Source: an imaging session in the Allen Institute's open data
# Inhibition under an hour of unbroken stripes: cells kept going, cells set free, and waves that come with licking

A stationary picture might seem to give visual cortex little to do. In this mouse it shaped the activity of inhibitory neurons for a full hour. Stripes filled the screen without a break, occasionally switching orientation, and only when they disappeared did their effect become plain. About a fifth of the inhibitory cells, mostly near the surface, leapt up, usually to their highest sustained activity of the session. A deeper group, which the stripes had kept active, fell quiet.

That deeper group also had a rhythm. The mouse was at an early stage of training and tested the water spout about every three seconds. These tests came with waves of inhibitory activity about as large as the response to a real change on the screen, and the waves were strongest in the cells that depended most on the stripes.

## The circuit and the experiment

Inhibitory interneurons in primary visual cortex (V1) fall into a few families. Parvalbumin (PV) cells rapidly inhibit the cell bodies of excitatory neurons. Somatostatin (SST) cells inhibit dendrites and respond well to large, high-contrast patterns. VIP cells, common in upper layer 2/3, mainly inhibit SST cells and are inhibited by them in return. Layer 1 holds further types, including the slowly acting neurogliaform cells.

Here all inhibitory families were targeted with the calcium indicator jGCaMP8s, in a 21-week-old male mouse. A two-photon microscope followed eight planes, 30 to 308 µm deep, in a column of V1 400 µm wide, about 11 times a second. This account concerns 357 cell bodies with clear signals. Activity is given as ΔF/F, the percentage by which fluorescence exceeds a cell's baseline. The families could not be told apart, so every assignment of a cell type below is a guess.

The head-fixed mouse stood on a running disc and faced a static grating, which in this protocol has bars about 12° wide (Garrett et al., 2020, eLife). The grating switched to the perpendicular orientation 235 times, typically ten seconds apart, with no blank between. A lick within a second of a change earned water, and a premature lick postponed the next change. Sixteen changes came with free water. About 20 seconds without a grating, presumably a grey screen, were recorded at each end of the hour.

For 36 minutes the mouse worked eagerly and crudely. It answered 91 of 94 changes, but it also licked on 10 of 14 sham trials and cut short 510 trials by licking early. It was not merely guessing. After pauses of two to five seconds it licked within a second of 96% of changes, where its own rhythm predicted 57%. Then, having received about 0.9 ml of water, it abruptly quit. Despite two later licking spells, it answered only 3 of the next 125 changes and spent nearly half of the remaining time running.

## 1. The grating keeps one group going, and its end releases another

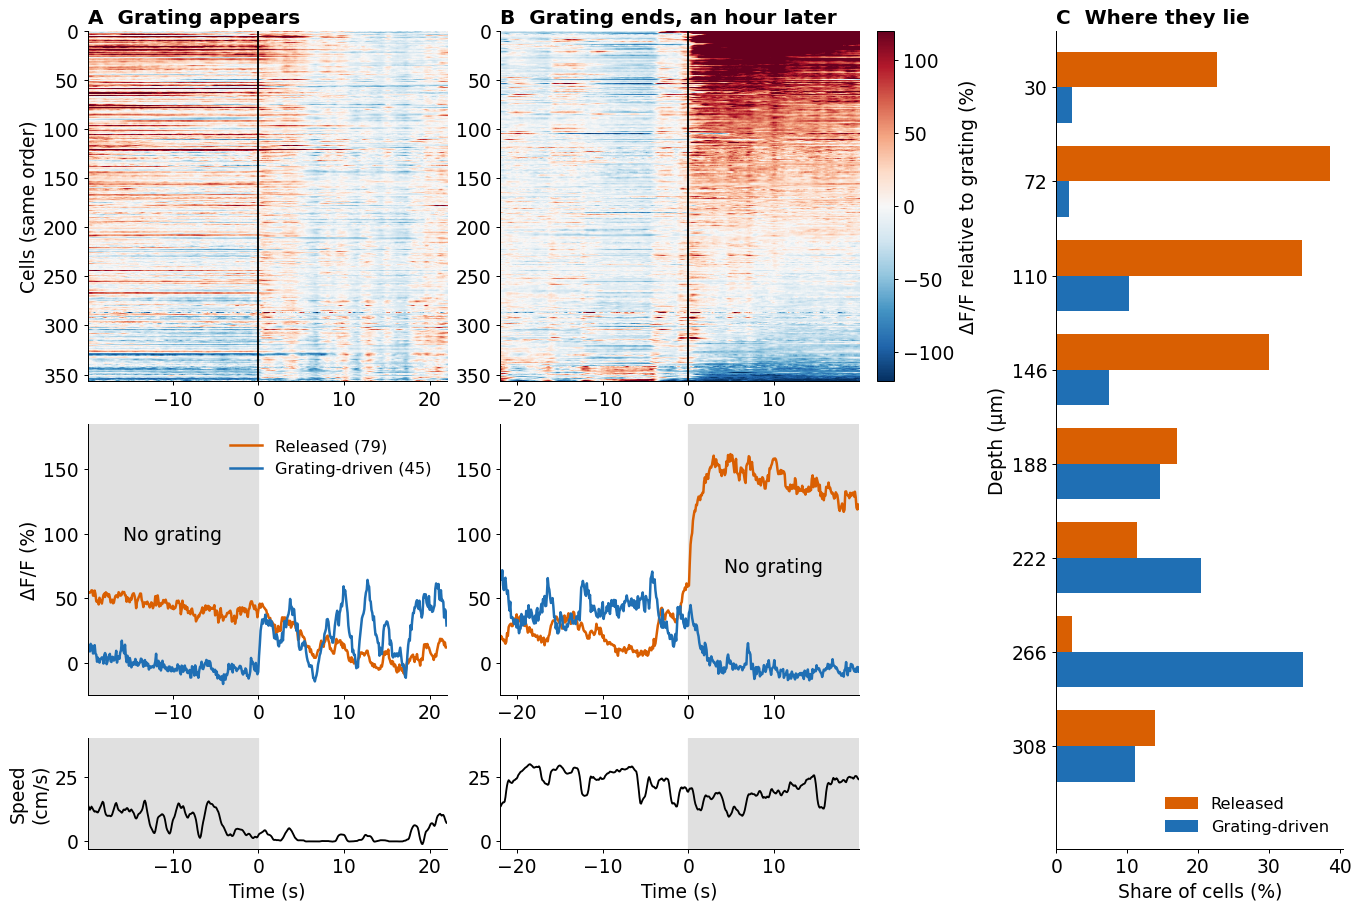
When the grating ended, 79 cells (22%) became more active than in any comparable 16-second stretch of running in front of it (panel B). I call these the released cells. Their mean activity rose from 32% ΔF/F in the last minute to 143%, and they were still at 126% when the recording stopped 20 seconds later. They had begun to climb just beforehand, following the last change, but the main jump came within a second of the grating's end. For 67 of them, no stretch of the entire hour had been as active. An ordinary stretch set such a record in at most 19 cells.

Another 45 cells (13%) did the reverse. These grating-driven cells fell from 43% to −5%, with half of the fall complete in 1.4 seconds. The mouse neither licked nor sped up; it slowed a little, from 24 to 18 cm/s.

The ending happened only once, and a few ordinary stretches quieted as many cells, but the beginning offers an independent test (panel A). When the grating first appeared, 41 of the 45 grating-driven cells gained activity. At matched running speeds they stood near zero before it and at 35–50% throughout the hour.

The test is less decisive for the released cells. Of the 79, 72 lost activity, but the mouse also stopped running, which alone often did as much. At matched speeds they fell from 44% before the grating to 24% in its first ten minutes, then crept back to 48% after the mouse quit. Their final leap went far beyond their level before the task, so it may include a rebound.

The groups occupy different depths (panel C). Released cells made up 32% of cells down to 146 µm and 11% below. Grating-driven cells made up 5% above that line and 21% below. Released cells were also smaller, about 12.5 µm across against 15 µm. The two groups are the ends of a continuum, with most cells in between.

Other work shows that high-contrast drifting gratings suppress VIP cells and drive SST cells (Millman et al., 2020, eLife). Depth, size and behaviour suggest that many released cells are VIP cells, held down by grating-driven SST cells, although those in layer 1 may be other types. What this session adds is duration. After an hour of continuous contrast the drive had not worn off. The case for equally lasting suppression rests on the single ending.

## 2. The two groups take turns during running, which lifts both

If the two groups inhibit each other, they should also take turns while the grating is on. During sustained running they did. Their second-by-second activity was negatively correlated (r = −0.34), and the sign was the same for each of the four gratings used. Random groups of the same sizes moved almost in unison (r = 0.94). When the mouse sat idle, the opposition gave way to near independence (r = 0.08).

Running itself did not tip the balance towards the released cells. It raised the activity of 255 of the 357 cells and lowered it in only 24, and the population mean went from 18% at rest to 41%. Released cells gained 23 points and grating-driven cells gained 32.

If these are VIP and SST cells, this goes against the simplest account of locomotion, in which running excites the first and thereby silences the second. It agrees with the finding that running enhances SST responses when a large stimulus is present (Dipoppa et al., 2018, Neuron). Perhaps movement supplies excitation to both groups, while mutual inhibition decides how they share it. Opposed inputs from elsewhere could produce the same correlations.

## 3. Probing licks come with a wave of inhibitory activity

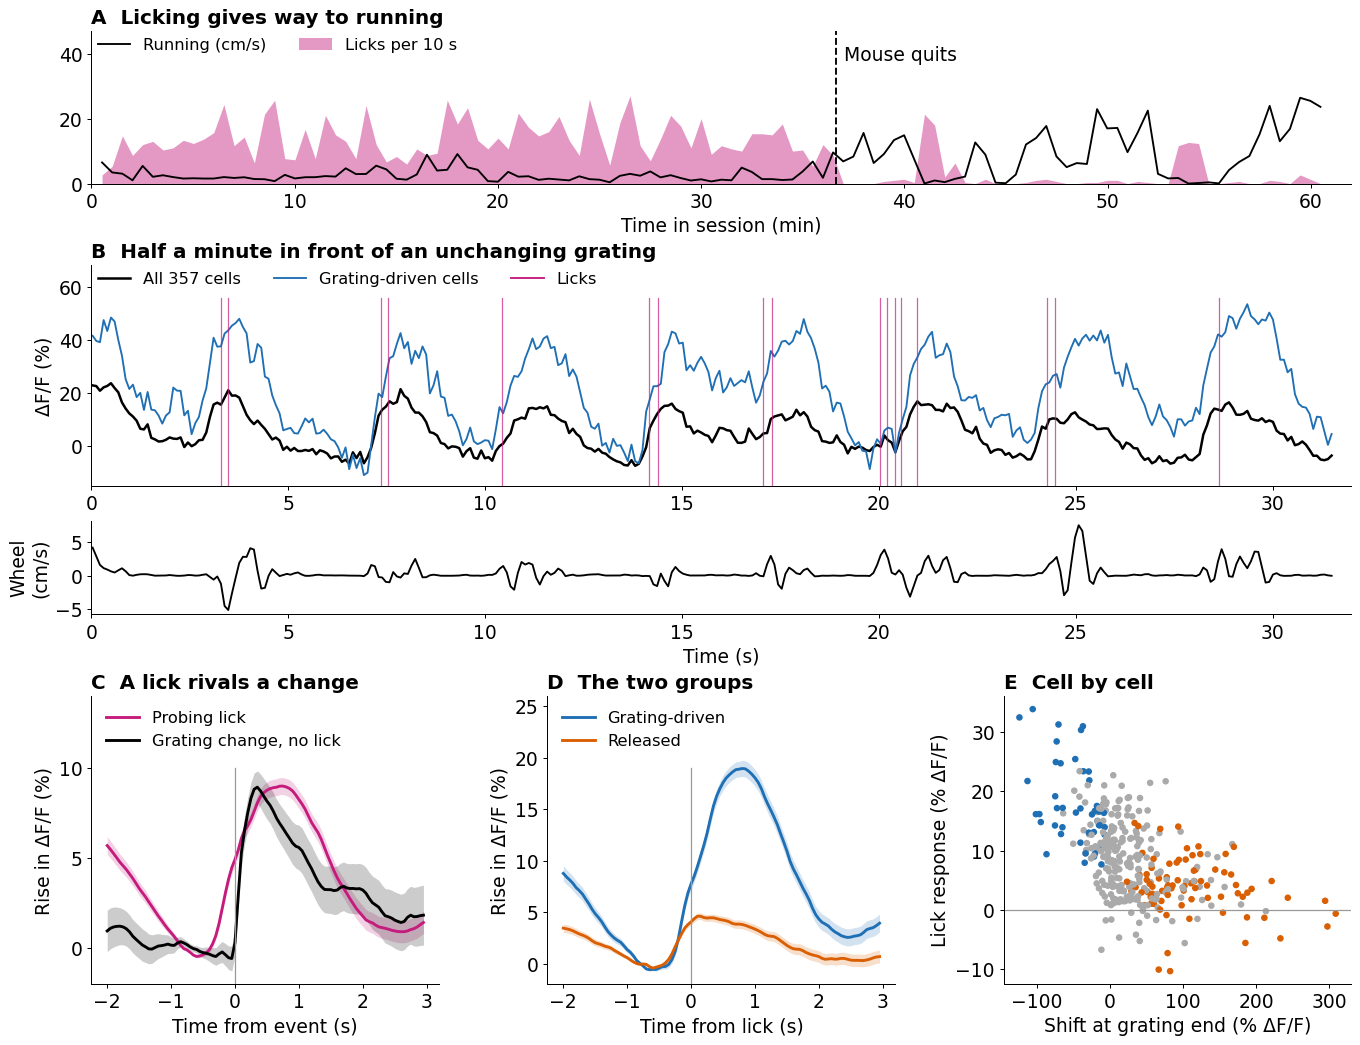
While it worked, the mouse probed the spout with short bouts, typically two licks and a small shuffle on the disc. The bouts came a median of 3.2 seconds apart, and half of the intervals lay between 2.6 and 3.8 seconds. The inhibitory population rose and fell with them although the screen did not change (panel B shows a particularly clear stretch).

Across 395 unrewarded probes, 313 cells (88%) were reliably excited and 12 were suppressed. The population rose on 84% of individual probes. The mean rise was 8.6% ΔF/F, compared with 7.2% for a real grating change that drew no lick (panel C). The wave began about 0.3 seconds before the tongue touched the spout and peaked 0.75 seconds after. Its start therefore cannot be a reaction to finding the spout dry.

The surprise is which cells carried it. VIP cells are known for following movement and arousal, yet the VIP-like released cells rose by only 3.9%. Grating-driven cells rose by 17.7% (panel D). Across all cells, the more activity a cell lost when the grating ended, the larger its lick response (rank correlation −0.58, panel E). This also held among cells at the same depth (−0.41). The wave may even carry a trace of the picture, since cells tended to rise more when their preferred grating was showing (r = 0.32, just beyond what shuffled gratings gave).

The wave is not specific to the tongue. On 37 occasions the mouse started moving the disc without licking, and much the same cells responded (rank correlation 0.86). Nor does it measure locomotion, because the probes with the least disc movement had full-sized waves. Brain motion is an unlikely source. It should brighten some cells and dim others, whereas cells that brightened and cells that dimmed as the focus slowly drifted had similar waves. Even with all surrounding background fluorescence subtracted, 269 cells still rose.

Two mechanisms fit. A brief pulse of arousal or motor-related input could amplify whatever visual drive a cell already receives. Alternatively, each fidget could move the eyes or eyelids and refresh the stripes on the retina. Without eye measurements the two cannot be separated. Between changes, the probes explained about a fifth of the variance in the grating-driven group's activity, and 6% in the whole population's.

## 4. Interneurons keep reporting which stripes are on the screen

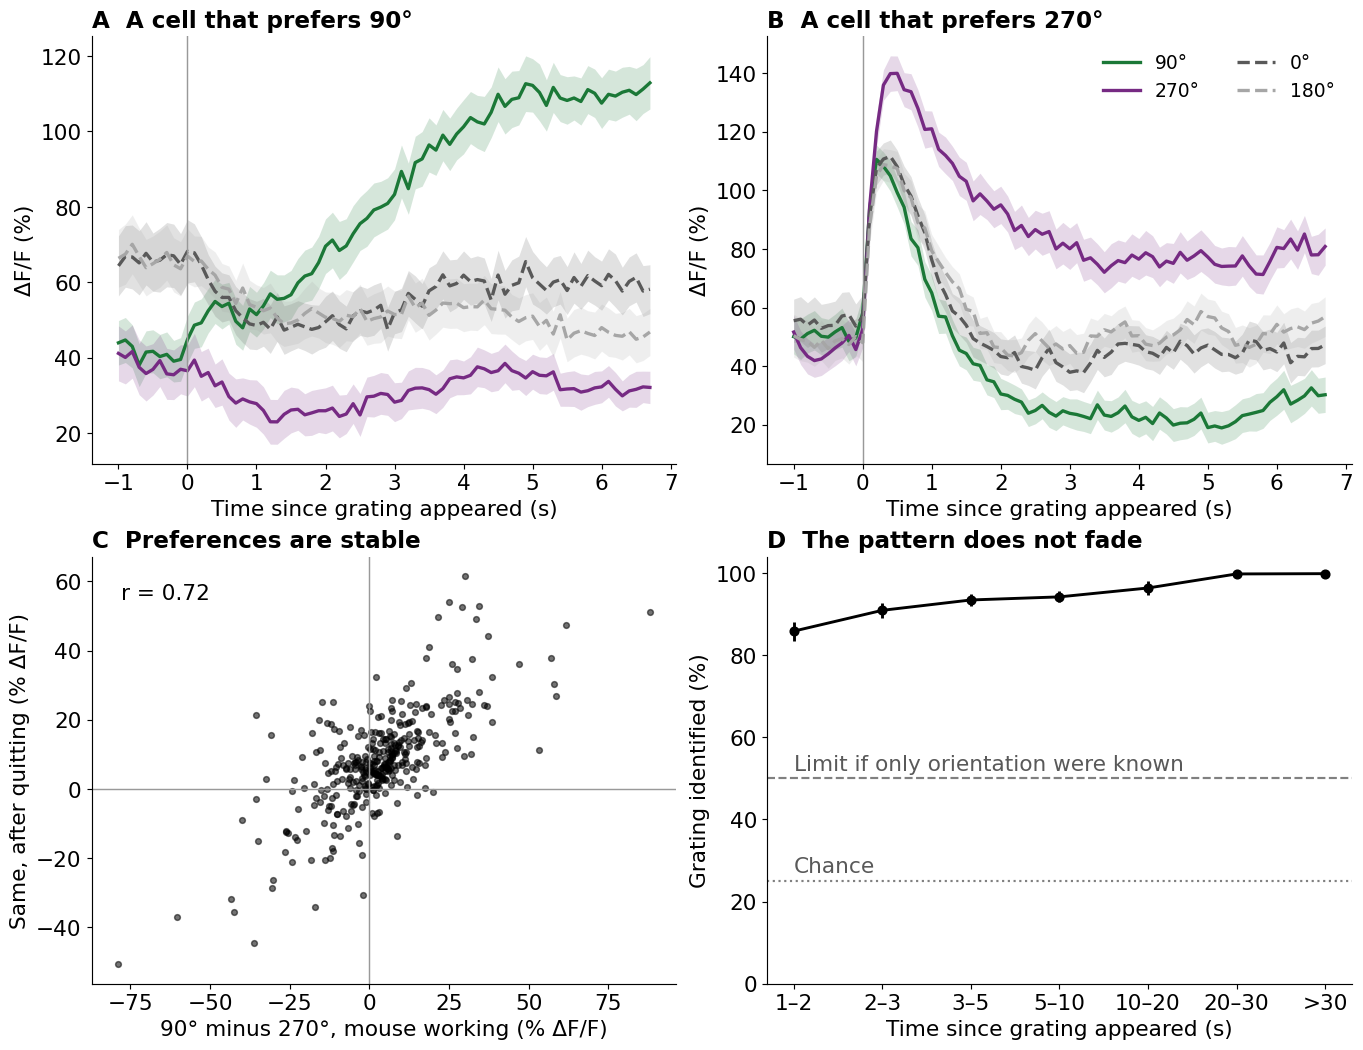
The task used four gratings, at 0°, 90°, 180° and 270°. Gratings half a turn apart have the same orientation and mean the same thing to the mouse. They presumably differ only in where the light and dark bars fall. Interneurons are often described as broadly tuned cells that pool their neighbours' activity, so they might be expected to ignore this difference.

They did not. From two seconds after a change onwards, 232 cells (65%) held different levels of activity for the 90° and 270° gratings, after allowing for running and time in the session. That is comparable to the 193 cells (54%) that distinguished the two orientations. About 100 cells (28%) distinguished 0° from 180°. Among cells that separated 90° from 270°, the median difference was 13 points of ΔF/F. In the strongest cases, two gratings of identical orientation were the cell's best and worst stimuli (panels A and B). Some cells took about five seconds to reach their plateau.

These preferences were lopsided, with 187 cells favouring 90° and 45 favouring 270°. They were also stable between the working period and the period after quitting (r = 0.72, panel C).

One second of population activity identified which of the four gratings was present 96% of the time, on parts of the session held out for testing. Chance was 25%, and running and licking alone gave 26%. Every depth carried the information, with single planes giving 77% to 89%. Accuracy was above 99% for gratings that had been standing for more than 20 seconds (panel D), far too long for leftover calcium from the onset. The apparent climb arises mainly because most long presentations came while the mouse worked, when accuracy was about 98% from early on. The pattern was less legible during idle rest (83%).

The probable reason is retinotopy. This small column views a limited patch of the screen, and wide bars can place that patch mostly in light or mostly in dark. Cells that pool local inputs would inherit the same bias, which would explain the lopsided preferences. The result would then say more about local light, dark and edges than about fine tuning in single interneurons. Small eye movements may be what keeps the signal alive.

## 5. Deeper cells answer a change fastest and hardest

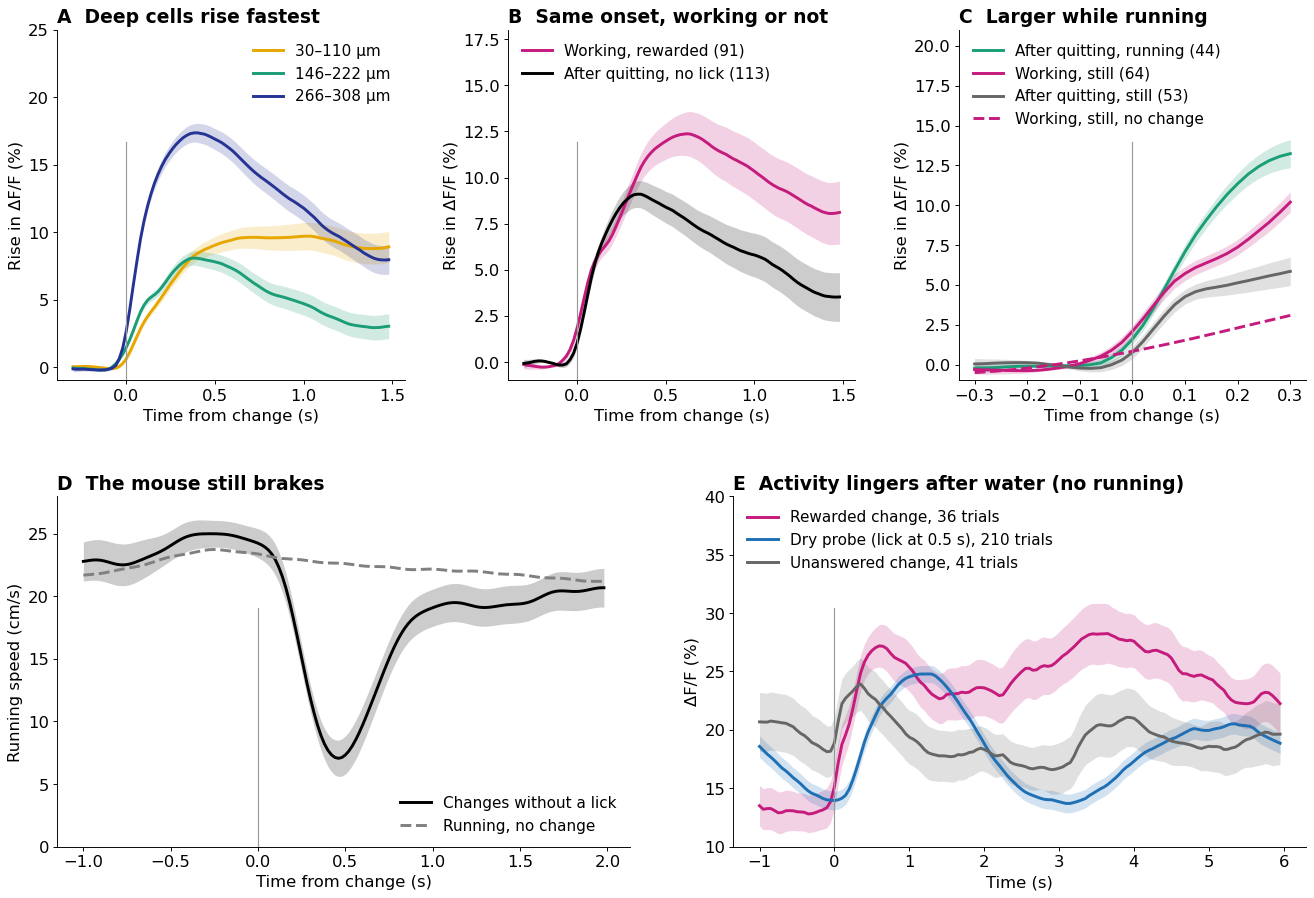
A change of grating excited 289 cells (81%) and suppressed 16 (4%) within 0.6 seconds. The response began within one imaging frame, and sham changes produced none. The suppressed share is probably an underestimate, since it reached 13% when background fluorescence was subtracted in full.

Cells at 266–308 µm rose by 16% on average, against 7% in the shallower planes (panel A). The gradient was uneven: 20% at 266 µm, 5% at 110 µm and 10% at 30 µm. The deep response was half complete in about 0.08 seconds and peaked at 0.36 seconds. Cells at 30–110 µm needed about 0.2 seconds to get halfway (0.14 when no lick followed) and then held a plateau for over a second. Grating-driven cells responded five times as strongly as released cells (20% against 4%).

The deepest planes lie nearest layer 4, the main entry point of visual input, which may explain their strong response. But the superficial lag is too long for travel across a few synapses. It more probably reflects cell types whose firing, or calcium, builds more slowly.

## 6. After the mouse quits, its cortex and its legs still register the change

The near-total loss of responding had no counterpart in the first response of the interneurons. In the first 0.2 seconds, they rose by 6.2% for rewarded changes and by 6.3% for changes that drew no lick after quitting (panel B). The same cells took part in the same proportions (r = 0.93). The pattern seen on rewarded trials picked out 94 of the 113 unanswered changes, and it wrongly flagged only 2 of 113 moments without a change. The responses parted later, as the working mouse licked.

The early response did depend on running (panel C). After quitting, it was 8.6% when the mouse was running and 4.8% when it was still. A still mouse that was working gave 6.6%, but its next lick wave was often already starting. Equal pauses in licking brought a rise of 1.8% with no change at all, which accounts for the difference. Running thus seems to raise the visual gain, whereas working had no detectable effect, although the two periods also differ through slow drift of the focus.

The mouse also showed that it still saw the changes. When one arrived during running, it braked (panel D). Speed began to fall at about 0.17 seconds, dropped from 24 to 7 cm/s by half a second, and mostly recovered within a second. Speed at least halved on 25 of 41 such changes (61%), against 22% of other moments of running. None of these trials involved a lick or a reward.

Quitting therefore looks like a loss of interest in water rather than a failure to see. The braking could be a remnant of the learned response or an innate arrest, which V1 can trigger through the superior colliculus (Liang et al., 2015, Neuron). The size of the interneuron response did not predict how hard the mouse braked (rank correlation −0.07), so nothing here shows that these cells control it.

Rewarded changes left a lingering rise (panel E). On trials without running, the population climbed from 13% to 26% two to five seconds later, against 17% after dry probes and 19% after unanswered changes. Released cells, which dry probes barely moved, rose from about 11% to 22%. VIP cells across the cortex respond to reward (Szadai et al., 2022, eLife), but here reward cannot be separated from the licking and arousal of drinking.

## 7. Activity is dense, and burstier towards the surface

These interneurons, chosen for their clear signals, were far from sparse. The median cell was measurably above its own floor for 67% of the hour. It produced about 4.5 large transients a minute, each about 64% ΔF/F high and 1.9 seconds wide, which probably reflect episodes of many spikes. Activity was also widely shared. Of all cell pairs, 91% were positively correlated, and one common fluctuation accounted for 35% of the second-to-second variance.

The character of the activity changed with depth. Deep cells varied continuously around a raised level, while superficial cells more often made occasional large excursions. Skewness, a measure of that burstiness, was 1.1 at 30–110 µm and 0.5 at 222–308 µm. The gradient was equally strong among the cleanest signals. Of the 18 burstiest cells, 16 lay at 146 µm or above. This is what one would expect if deep cells receive steady visual drive while superficial cells escape inhibition only now and then, although intrinsic differences between types could do the same.

## What this session suggests

In this one mouse, static gratings kept a mostly deep group of V1 interneurons active for an hour and appeared to restrain a mostly superficial group. Each grating set its own pattern of activity, and the animal's movements came with repeated surges in the deep group. Quitting the task altered the early visual response less than the difference between running and rest did.

My guess is that this stage of training keeps SST-like inhibition of dendrites high and VIP-like disinhibition low. The next stage inserts grey gaps between flashed gratings, and it should shift that balance for purely sensory reasons, before any further learning. Testing this would require the molecular identities of these cells, a record of the eyes, and more than one ending of the grating.

